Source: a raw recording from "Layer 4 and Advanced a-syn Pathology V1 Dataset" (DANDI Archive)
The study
Mice were injected in primary visual cortex (V1) with alpha-synuclein preformed fibrils, which seed Lewy-like aggregates, and neuronal calcium was later imaged in vivo. Thy1-jRGECO1a mice were used for the advanced stage, 11-13 months after injection. The file does not say whether this mouse (1218) got fibrils or was a control.

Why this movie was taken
It is one of many runs collected to follow V1 activity; this is a spontaneous activity run at 11 months. Two-photon imaging of jRGECO1a, a red calcium indicator in excitatory neurons that brightens when they fire and does not label aggregates. Left: fluorescence, fixed contrast. Right: same field, rise above each pixel's 30th percentile in this clip (dF/F), black 0% to white +75%; fine speckle is noise and embossed edges are tissue motion. The clip covers 59.6 s in 150 frames, about 0.4 s apart, each averaging 4 raw frames (10 Hz; raw frames 2142-2741 of 3000), so brief events are blurred. Frames were rigidly aligned (largest shift 5 px) and smoothed in space and time. Scale not recorded; the view may be rotated or mirrored. It was not chosen for its content and may be uneventful.

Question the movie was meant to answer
Which cells or areas, if any, change in calcium signal during the spontaneous run, when, and are any changes isolated or shared across the field?

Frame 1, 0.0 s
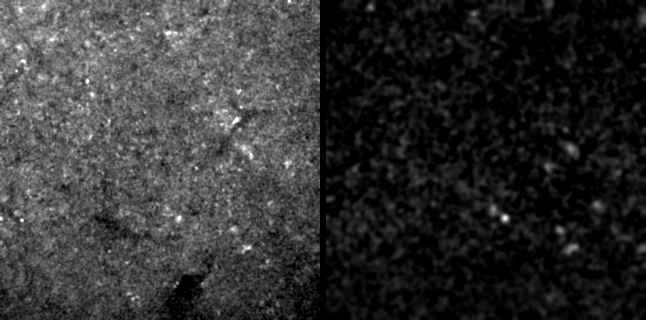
This is the primary visual cortex of a living mouse, where excitatory neurons carry jRGECO1a, a sensor that brightens as it binds calcium. When a neuron fires, voltage-gated channels let calcium in; the signal rises within tens of milliseconds and then falls as pumps and exchangers clear it, with a half-decay of about 0.11-0.18 s in Thy1-jRGECO1a lines (PMC6181368). Without a set visual stimulus, recurrent, thalamic and arousal-related inputs drive firing that can be sparse and cell-specific or shared across the network. In other work, fibril injection into the striatum raised spontaneous activity and synchrony in somatosensory cortex (PMC8643497), but this animal's treatment is unknown and aggregates are unlabelled here.

At this moment the network is mostly quiet. Dense neuropil gives an even, grainy glow, interrupted by dark gaps that are probably blood vessels, and most tissue sits near its dF/F baseline. A handful of compact sites are raised: the strongest, at about 50%, lies between a thin dark, vessel-like streak and the large dark gap, while an elongated one just below the streak and a few lower in the field are weaker. They suggest local activity in a few cell bodies or processes. Many bright puncta in the fluorescence show no matching rise, so they may be static: jRGECO1a accumulates in lysosomes in these lines (PMC6181368), and aged neurons hold autofluorescent lipofuscin. One frame cannot show whether the raised sites are rising, decaying or noisy.

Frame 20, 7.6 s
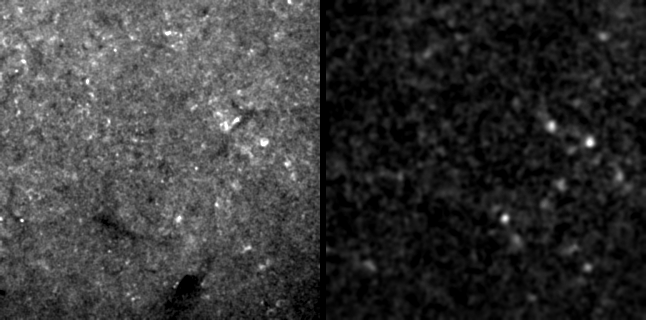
Individual neurons, or their processes, take turns firing in brief episodes while most of the network stays near baseline. The elongated site by the vessel-like streak was genuinely active: it sinks to baseline by 2.4 s, climbs again from 2.8 s and peaks at about 3.6 s. Its immediate neighbour follows and peaks nearly a second later, at 4.4 s, and a more distant site below is highest at 4.0-4.4 s, so the three overlap without firing in step. All have weakened by 5.2 s, and the adjacent pair is close to baseline by 6.4 s, as expected when firing stops and calcium is cleared. Signals lasting over a second probably reflect bursts rather than single spikes.

Two other sites near the streak then climb from about 6.0 to 7.6 s. A lower site, bright at first but quiet from 2.4 to 6.4 s, also returns, with several weaker ones. This overlap may reflect shared input or chance: the neuropil has lifted only slightly, from about 4% at 6.4 s to 6% at 7.6 s, which is not yet a field-wide event. The dark vessel-like gaps look slightly different now, so a small focus shift could contribute to the changing signals.

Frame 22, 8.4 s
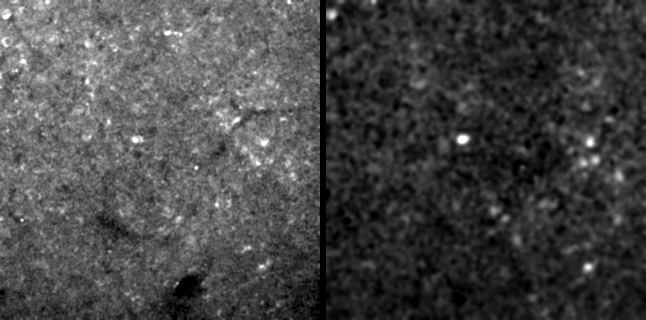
Activity becomes partly shared: within 0.8 s the neuropil doubles, from about 6% to 12%, in every part of the field, most strongly in the upper half. Broad input to many axons and dendrites, perhaps arousal-related, would do this. Against that background a new neuron, or one of its processes, lights up well away from the earlier cluster. It is near baseline at 7.6 s, clear at 8.0 s and the strongest signal in the field by 8.4 s, probably because successive spikes add calcium faster than it is cleared. Of the two streak-side sites that climbed together, one fades and the other stays raised, so their activity is not locked together. Two compact sites beside the persistent one strengthen, while the lower site falls sharply.

Ring-like cell bodies also come into view in one corner, and the vessel-like gaps and fine texture change shape. That change is already under way at 8.0 s, together with the new site and the neuropil, so tissue probably shifted in depth at the same moment. Movement of the animal could cause both the shift and the extra input. The shift could also fake some of the gains and losses, including part of the new site's rise.

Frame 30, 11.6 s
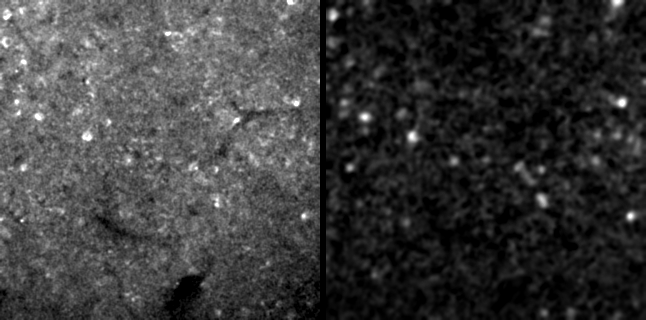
The shared rise holds as a plateau and then lets go: neuropil stays at 12-13% across the field from 8.4 to 10.4 s and falls to about 7% by 11.6 s. During it the number of locally raised neurons or processes climbs from about seven to thirteen, the fullest overlap so far, yet they enter and leave at different times. The distant site that led at 8.4 s has lost over a third of its signal by 9.6 s and is near its surroundings by 11.2 s. A compact site below the streak cluster jumps between 8.8 and 9.2 s to near the top of the display range, holds until about 10.8 s, then weakens. The persistent streak-side site and its paired neighbours drop together by 11.2 s, as others rise, including one along the vessel-like streak at 10.4-10.8 s and two on the opposite side of the field.

Shared drive that raises excitability while each neuron bursts on its own schedule would give a broad plateau with staggered cells inside it. But the vessel-like gaps and tissue texture stay altered throughout the same seconds, as if the brain were held at a slightly different depth. That shift may therefore reveal some of these cells, and it remains a rival for part of the neuropil change.

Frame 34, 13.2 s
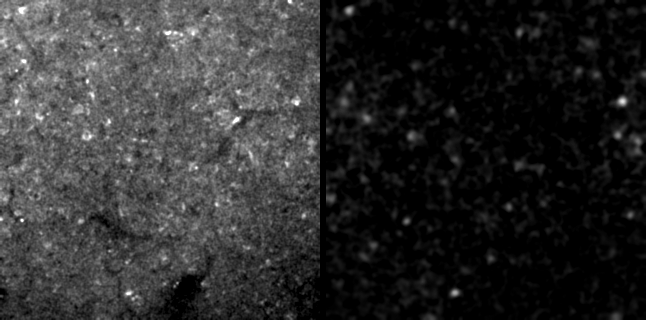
The active neurons fall quiet one after another as the neuropil loses the rest of its rise, from about 7% to 2%, so the broad episode that began near 8 s is ending. On the side opposite the streak cluster, one site drops by 12.0 s, while its brighter neighbour holds through 12.4 s and then fades, leaving a ring in the fluorescence. That ring suggests a cell body with the sensor largely excluded from its nucleus. Below the streak, the elongated site declines steadily, whereas two sites just above it strengthen at 12.0 s and fade by 13.2 s. Such different timings fit separate bursts ending and calcium being cleared cell by cell.

The site at the far end of the vessel-like streak stays strongly raised throughout, probably through repeated firing, though a bright structure held in focus could look similar. A new site beside the large dark gap becomes clear only at 13.2 s. The vessel outlines and tissue texture drift back gradually over the whole interval rather than in one frame, so returning depth may contribute to much of the fading but does not single out the new site.

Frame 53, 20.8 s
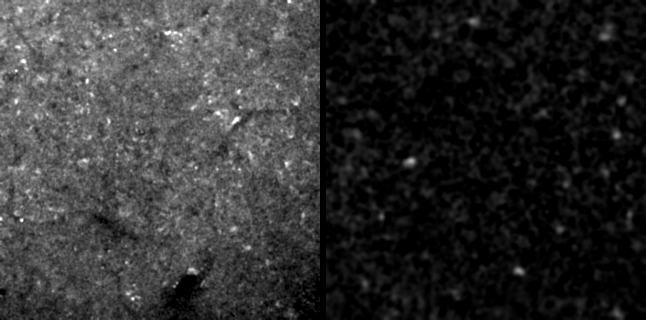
Activity rebuilds on the streak side as a brief overlap of several neurons or processes, then collapses, without becoming a field-wide event. The far-end streak site weakens by 14.4 s, is lost by 16.0 s, returns at 18.4 s and is strong from 18.8 to 19.6 s, which suggests a renewed burst. A nearby edge site stays raised from 15.6 s, while a site below the streak flares at 16.8 s and has largely faded by 18.4 s. Farther below, another is active twice, around 17.2-18.4 s and again at 19.6-20.0 s with a dip between, as in two separate bursts. A site beside the near end flares only at 19.6-20.0 s.

These staggered onsets, with neuropil never above about 4%, favour loosely shared input or chance over a synchronous network burst. By 20.8 s all four sites bright at 19.6 s have dropped, while a weaker one appears across the field and another, on the border of the large dark gap, persists as it has since 19.6 s. Vessel outlines and tissue texture hardly change over these last frames, so this turnover is more likely real firing and clearance than a change of depth.

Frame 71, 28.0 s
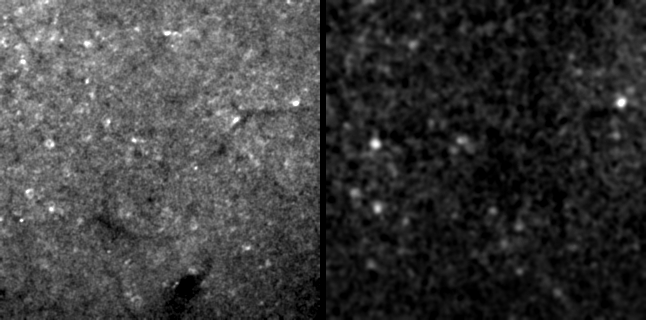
After a lull at 21.6-22.0 s the whole field brightens briefly, and several neurons or processes become active as it does. Neuropil rises from below 2% to about 6% in every part of the field at 22.4-22.8 s and is back to 2% by 23.6 s, while vessel outlines change only slightly, so a short pulse of shared input is the better reading. A site between the streak and the large dark gap begins rising at 22.0 s, peaks at 22.8-23.2 s and is nearly gone by 24.4 s, consistent with a short burst followed by calcium clearance. At 23.2 s the far-end streak site, its neighbour just below and sites deeper in the field are also bright. Their activity then separates: the far-end site weakens, then strengthens by 26.4 s as that neighbour fades. The vessel outlines barely differ between 25.6 and 26.8 s, so this split favours cell-specific firing over depth motion.

By 28.0 s the far-end site is still strong, several sites light up across the field, some as ring-like cell bodies, and the neuropil rises again almost everywhere, from under 2% to about 8% in a little over a second. That could be shared input, but this time the tissue texture and vessel outlines change as well, so depth motion may explain part of it.

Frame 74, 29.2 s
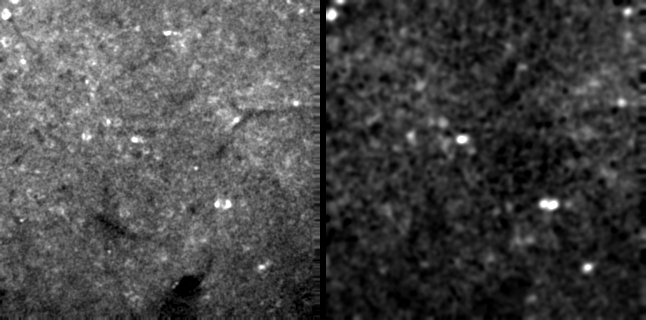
The field-wide rise of 8-11 s is repeating: neuropil climbs from 8% to 13%, most in the upper field, and several of the same neurons or processes return with it. Between the streak and the large dark gap, a tight pair of sites goes from low at 28.4 s to strong at 28.8 s and brighter still at 29.2 s. Only one of the two was lit near 10 s, so they are probably neighbouring cells with shared input rather than parts of one cell body. The mid-field site, a site lower in the field and one at the field's corner also brighten, and all three were bright in the earlier episode too.

The recurrence fits one ensemble recruited twice by the same kind of state, perhaps arousal. But vessel outlines and fine texture move to much the same altered form as at 8-11 s, and the field also slips slightly sideways from 28.8 s, so the brain itself moved. Returning to one displaced plane could show the same cells again without identical firing. The mid-field site, raised since 28.0 s and climbing, therefore carries no special weight for real spiking. The far-end streak site declines only a little, and the sites across the field fade at different rates, so the cells are still not moving as one.

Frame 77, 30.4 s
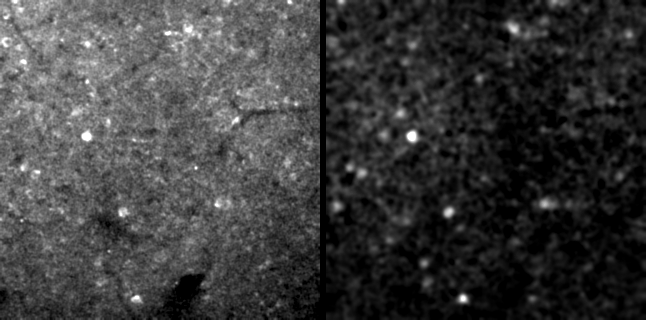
The shared rise peaks and breaks. Neuropil reaches about 14% at 29.6 s, the number of locally raised sites is highest at 30.0 s, and by 30.4 s the background has fallen to 8%. Within this, activity passes from the mid-field neuron to a neighbour. That neighbour, already half risen at 29.2 s, reaches the top of the display range by 29.6 s, when the vessel outlines have barely changed, and stays there through 30.4 s, as expected if repeated spikes keep calcium high. The mid-field site weakens from 29.6 s and is nearly lost by 30.4 s, so the two do not fire in step.

The tight pair holds through 29.6 s, then dims unequally, as two separate cells would. From 30.0 s, weaker sites emerge in the upper field, beside a dark vessel-like patch and near the lower edge, the last two strengthening by 30.4 s. Vessel outlines and tissue texture stay in their altered form through 30.0 s and only begin to return at 30.4 s. The neuropil falls first and faster, most clearly around the streak and in the lower field, so fading shared input probably explains more of that loss than a change of plane.

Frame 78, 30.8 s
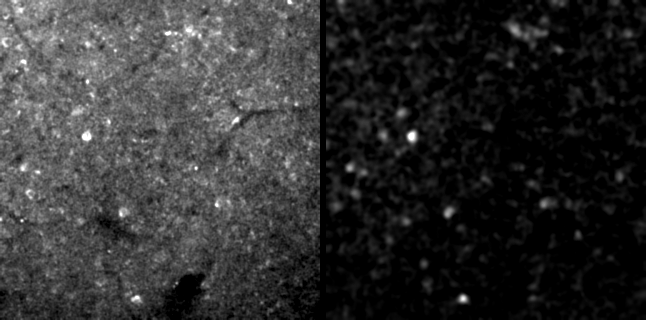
The population quiets further, and a few neurons stay active against a sinking background. The neighbour that took over at 29.6 s is still the strongest signal, near the top of the display range. With a half-decay of 0.11-0.18 s in these mouse lines (PMC6181368), calcium this high for over a second suggests continued spiking, or a burst only now ending. The cell near the lower edge also holds, while the one beside the dark vessel-like patch slips. Toward the far side from the streak, two adjacent sites separate: one holds as its partner fades, which fits independent firing.

The neuropil dims almost everywhere, to about 3% from 14% only 1.2 s earlier. Declining shared input could do this, since neuropil sums many axons and dendrites. The tissue is also drifting back toward its earlier plane, but vessel outlines and texture have made less than half of that return while the neuropil has lost most of its rise. A depth shift therefore contributes but is unlikely to be the whole cause. A faint ring-like cell body near the fading pair may be coming into focus, so its weak rise is not secure evidence of firing.

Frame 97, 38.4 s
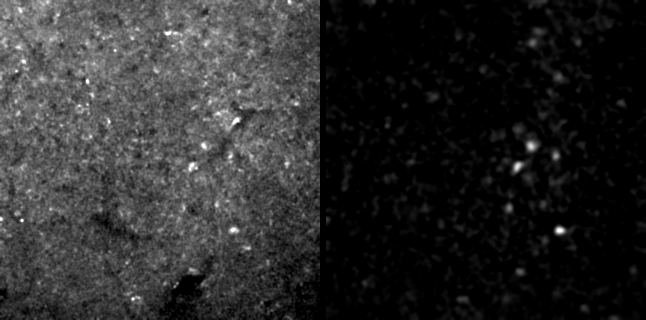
The network sinks to its quietest state of the clip so far, then a few neurons or processes around the streak become active. The cell that led at 30.8 s falls to about half its signal by 31.6 s and is near baseline by 33.2 s, so its firing tapers off rather than stopping at once. A site between the streak and the large dark gap peaks at 32.0-32.4 s and fades as one just below it brightens at 33.2 s, a staggered hand-over rather than a joint burst. The neuropil is already back to baseline by 31.2 s, although vessel outlines and texture take until about 33 s to recover.

At 34.4 s the neuropil lifts slightly, to about 3%, over much of the field and ring-like cell bodies brighten opposite the streak. Vessel outlines hardly change, so weak shared input is plausible, but this has collapsed by 35.6 s.

Two sites survive the near-silence at 36.8-37.2 s, both raised since about 34.4 s, and strengthen by 38.4 s, probably through renewed spiking. Two more appear beside the streak's near end, one of them already rising at 38.0 s. The tissue texture and the streak look the same before and after, so these are probably real, local bursts. Most neuropil stays dark.

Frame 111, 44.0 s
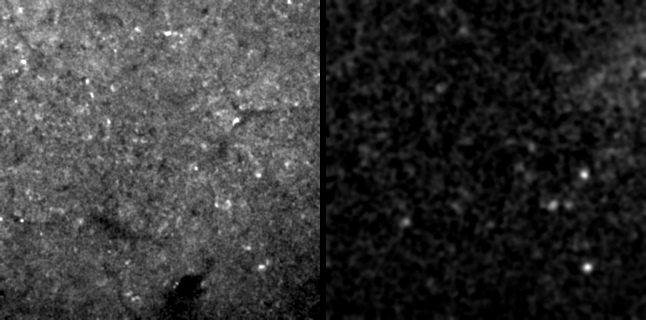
The local burst around the streak ends, the network stays sparse for about four seconds, and then a different handful of cells or processes brightens. The streak-side sites drop sharply between 38.4 and 39.2 s, fast enough for firing to stop and calcium to clear. Until 42.4 s neuropil stays near 2% and only isolated sites rise, one after another and seldom above about 45%. They include two between the streak and the large dark gap at 39.6-40.0 s, one near the lower edge at 41.2-42.0 s, and one of the earlier streak-side cells again at 41.6 s.

At 43.2 s a small group below the streak and a site farther down brighten slightly. By 44.0 s that lower site has dimmed while a neighbour flares, alongside an isolated site and an adjacent pair, one beside a ring-like cell body. Neuropil rises to about 5%, and most in the corner beyond the streak (7%), possibly from regional shared input. Tissue texture begins to change in these last frames, so depth motion may reveal some of these cells. The earlier streak-side burst is not open to that objection, because the texture and the streak were stable from 37 to 39 s.

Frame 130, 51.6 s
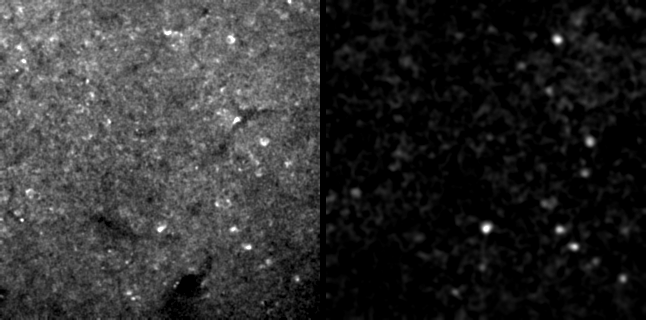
Activity builds into one of the fuller overlaps so far, then narrows to a few cells that stay active, while one part of the neuropil stays raised on its own. By 45.2 s, one member of the adjacent pair strengthens sharply while its partner stays weak. Cells or processes also flare below the streak, at the top of the field and on the opposite side, that last one only briefly. The pair then swaps: the first member falls by 46.8 s while its partner peaks near 47 s and fades, so the two are separate and not firing in lockstep.

A ring-like cell body near the top, bright by 46.4 s, stays raised through 51.6 s, outlasting its neighbour; repeated spiking probably keeps its calcium high. The cell below the streak dips at 48.0 and again near 50.0 s and recovers each time. The vessel-like streak looks much the same across these dips, which favours changing firing. A lower cell is strong from 48.8 s onward.

Neuropil peaks at 45.2 s, near 12% in the corner beyond the streak and 6-7% elsewhere. By 46.4 s the opposite side is back to 1% while that corner holds at 8%, and it rises again to 10% at 48.0 s, so input to that region is likelier than a field-wide event. By 51.6 s it has largely subsided, while a different site flares near the large dark gap.

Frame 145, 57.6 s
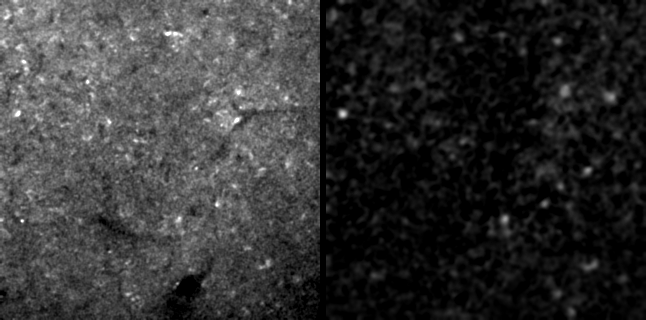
The network moves from a few sustained bursts into weaker, scattered firing. Below the streak and beyond the large dark gap, a lower cell strengthens by 52.8 s and holds at 53.6 s, then falls to near baseline by 55.6 s, while its gap-side neighbour fades earlier. The ring-like cell near the top stays raised to 53.6 s, drops sharply by 54.4 s and fires again briefly at 55.6-56.0 s. Their separate endings fit spiking stopping, and calcium clearing, cell by cell.

A tight pair of sites just above the streak rises from 54.8 s, peaks at 55.6-56.0 s and has lost about half or more of its signal by 56.8 s, probably a burst in one cell or adjoining structures. A site across the field appears at 56.4 s and leads at 57.6 s. The cell below the streak dips at 53.6 s and recovers at 54.4 s, as in renewed firing.

From 52.8 to 55.6 s the neuropil again lifts only in the corner beyond the streak, to 5-8% against about 2% on the opposite side, so a regional change recurs without a field-wide one. Vessel outlines and texture start to change from about 56.8 s, before any broad rise. The faint one at 57.6 s is therefore weak evidence for shared input; the clear changes remain local and staggered.

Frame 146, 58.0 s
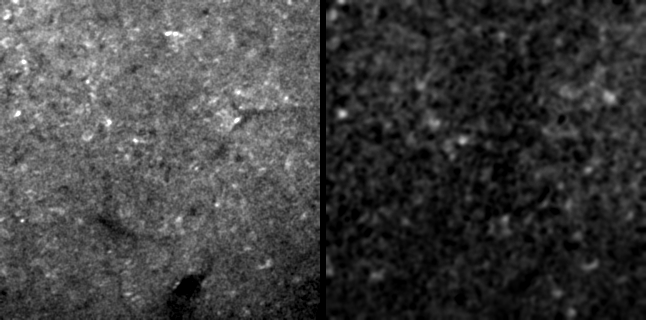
The neuropil brightens over nearly the whole field within 0.4 s, from about 4% to 10%, most in the upper part, while several local signals weaken. Shared or arousal-related input could raise calcium in many axons and dendrites at once. The tissue had already begun to shift, however: vessel outlines and texture were changing for almost a second before this jump. Now the inner part of the streak's lower arm fades and a ring-like cell body comes into view across the field. The background thus rises later and more abruptly than the shift, which favours some real input, as might follow a movement of the animal, but the two cannot be separated cleanly.

The site leading at 57.6 s and one beside the streak's outer arm stay bright through this change, so continued spiking or calcium still being cleared is plausible there. The compact site just above the streak dims and becomes diffuse, and two lower sites also fade. A small mid-field group brightens abruptly, at the same place that led at 8.4 s and returned at 28.8 s. Its third appearance, each time with the same kind of shift, fits either a cell recruited in the same state or a cell exposed by the same change of plane.

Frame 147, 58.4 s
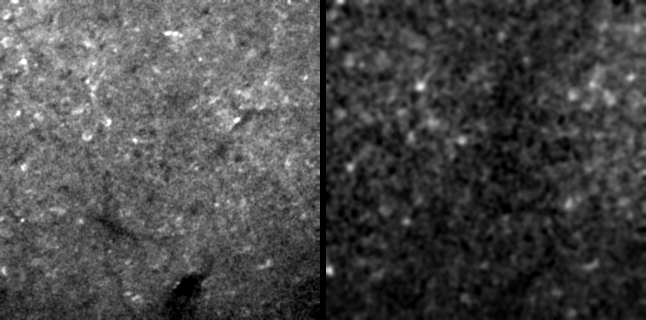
The neuropil rise strengthens everywhere, to about 17% in the upper field and 10-11% in the lower field, while the brightest local sites change. Shared input to many axons and dendrites, perhaps arousal-related, could sustain this. But ring-like cell bodies across from the streak look crisper and the streak's lower arm stays faint near its origin, so the tissue remains displaced in depth or tilt, and the field has slipped slightly sideways as it did near 29 s.

The site that led from 57.6 s weakens toward its surroundings, as expected if its spiking slowed and calcium cleared, though it could also have left the plane. The site by the streak's outer arm weakens as several neighbours brighten, including one that condenses from a diffuse patch. Across the field, one site roughly doubles to become the strongest, and new ones appear below it and at the field's edge. The mid-field group holds its level as the background rises around it, so it was not just a single-frame flicker. These mixed directions argue against one uniform network burst of cell bodies, even though the neuropil moves together.

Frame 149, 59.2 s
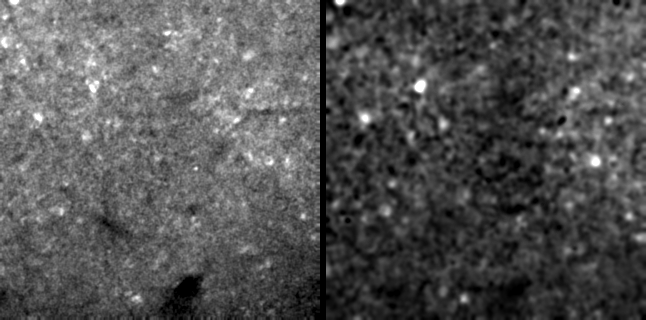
Three neurons, or their processes, on both sides of the field build up calcium together as the neuropil reaches its highest level yet, about 18%. The site across from the streak, already the strongest at 58.4 s, climbs to the top of the display range. A second site nearby and one below the streak's outer arm grow at 58.8 s and are strong by 59.2 s, with calcium probably entering faster than it is cleared. All three were also bright during the episode of 8-11 s, so the same cells appear to be recruited again.

The inner part of the streak's lower arm has been faint since 58.0 s and hardly changes while these sites climb. Their growth therefore occurs within a plane that was already displaced, which favours spiking over a new step in depth, although the fine texture is still drifting and could exaggerate the last gains. It may also explain why some mid-field and edge sites fade. The neuropil rise, which has covered the lower field since 58.0 s, continues there as well. The broad background and overlapping onsets allow shared input, but the mixed directions of individual cells still do not show one uniform burst.

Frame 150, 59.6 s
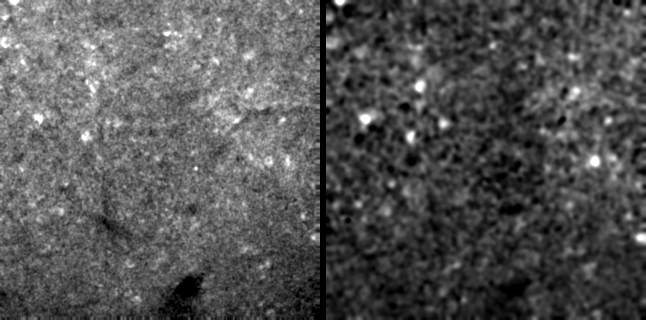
The clip ends inside its largest shared rise, with neuropil level at about 18% across the field and individual neurons, or their processes, diverging within it. The leading site across from the streak dims slightly, consistent with slower spiking and calcium being cleared. Its neighbour and the site below the streak's outer arm stay strong, probably through continued firing or calcium not yet cleared. A third site near that dimming leader strengthens from a weaker start; it is the location that stayed bright from 29.2 to 31.2 s. Another at the field's edge beyond the streak, already raised, brightens sharply.

Vessel outlines change little in this last step, so firing is likely behind the sites that stay strong, although the tissue remains displaced and the final frame is noisier. The neuropil has stopped climbing, and how long it would last is unknown. This is the third broad rise of the clip, after those near 8-11 and 28-30 s. Each came with a similar change in vessel outlines and with several of the same cells. A recurring state such as arousal or movement would link all of these, but the share owed to depth motion cannot be separated securely.

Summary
Excitatory neurons in mouse visual cortex fire under recurrent, thalamic and arousal-related input. Each burst lets calcium in, jRGECO1a brightens, and the signal falls as pumps and exchangers clear the calcium. For most of this minute the network stayed near baseline, with neuropil at 1-5%, while small, changing sets of cells or processes took turns. Three times the whole field rose: from 8.0 to 11.6 s (neuropil up to 13%), 27.6 to 30.4 s (14%) and from 58.0 s to the end (18%). In each the number of locally raised sites climbed from a handful to 13-15, but single cells started and stopped at different times. A brief field-wide pulse came at 22.4-22.8 s (6%), and from 44 s neuropil in the corner beyond the streak stayed raised for about 5 s after the rest had fallen. The quietest spells were near 22 and 36-37 s, and 39-42 s held only isolated sites. The three large rises came with the same change in vessel outlines and tissue texture, so the brain also moved, and depth motion probably added to many gains and losses then.

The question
The movie answers this partly. Isolated changes are clear: the far-end streak site (10.4-14, 18.4-20 and 22.8-29 s), the cell across from it (29.2-31.2 s), the ring-like cell near the top (46-54 s) and the streak-side burst at 38 s, when the tissue was stable. Most overlap loosely, with staggered onsets and separate endings. Shared change also occurred: neuropil rose in every part of the field in the three large episodes and in the short pulse at 22.4-22.8 s, when vessel outlines hardly moved. Depth motion is unlikely to be the whole cause of the large ones. After 30.4 s neuropil reached baseline about two seconds before the tissue returned to its earlier form, and near 57 s the tissue began to shift before the neuropil rose. How much of each rise is calcium remains open. No synchronous onset of cell bodies across the field was seen, but 0.4 s averaging could hide brief synchrony. Treatment is unknown, so nothing here can be attributed to fibrils.

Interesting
1. The three broad episodes share many of the same bright cells and the same altered tissue form. Arousal or running could recruit one ensemble and move the brain together; in other V1 recordings running activates a fraction of excitatory neurons, fewer in darkness than with visual stimulation (PMC5030095), and behaviour shifts the plane by several microns, which alters small structures more than cell bodies (PMC7318612). The alternative is that one displaced plane simply shows the same cells each time. Confidence: high for the recurrence, low for the cause. Test by recording pupil and running with a calcium-independent structural marker, z-stacks and labelled plasma.

2. One location across from the streak is raised only around those episodes (about 9-13, 29-32 and 59.6 s), first leaving a ring and later looking filled. It could be one repeatedly active neuron seen at slightly different depths or with high calcium. Sensor filling the nucleus is less likely, because the construct carries a nuclear export signal and no nuclear filling was found in Thy1-jRGECO1a lines (PMC6181368), although this animal is old. Confidence: moderate for recurrence, low for the cause. Test with three-dimensional tracking across sessions.

3. Several puncta stay bright with little matching dF/F. They may be sensor held in lysosomes, which occurs in these lines (PMC6181368), or lipofuscin in aged tissue. Confidence: moderate that they are static, low on identity. Test with emission spectra, sensor-negative littermates and lysosomal staining.

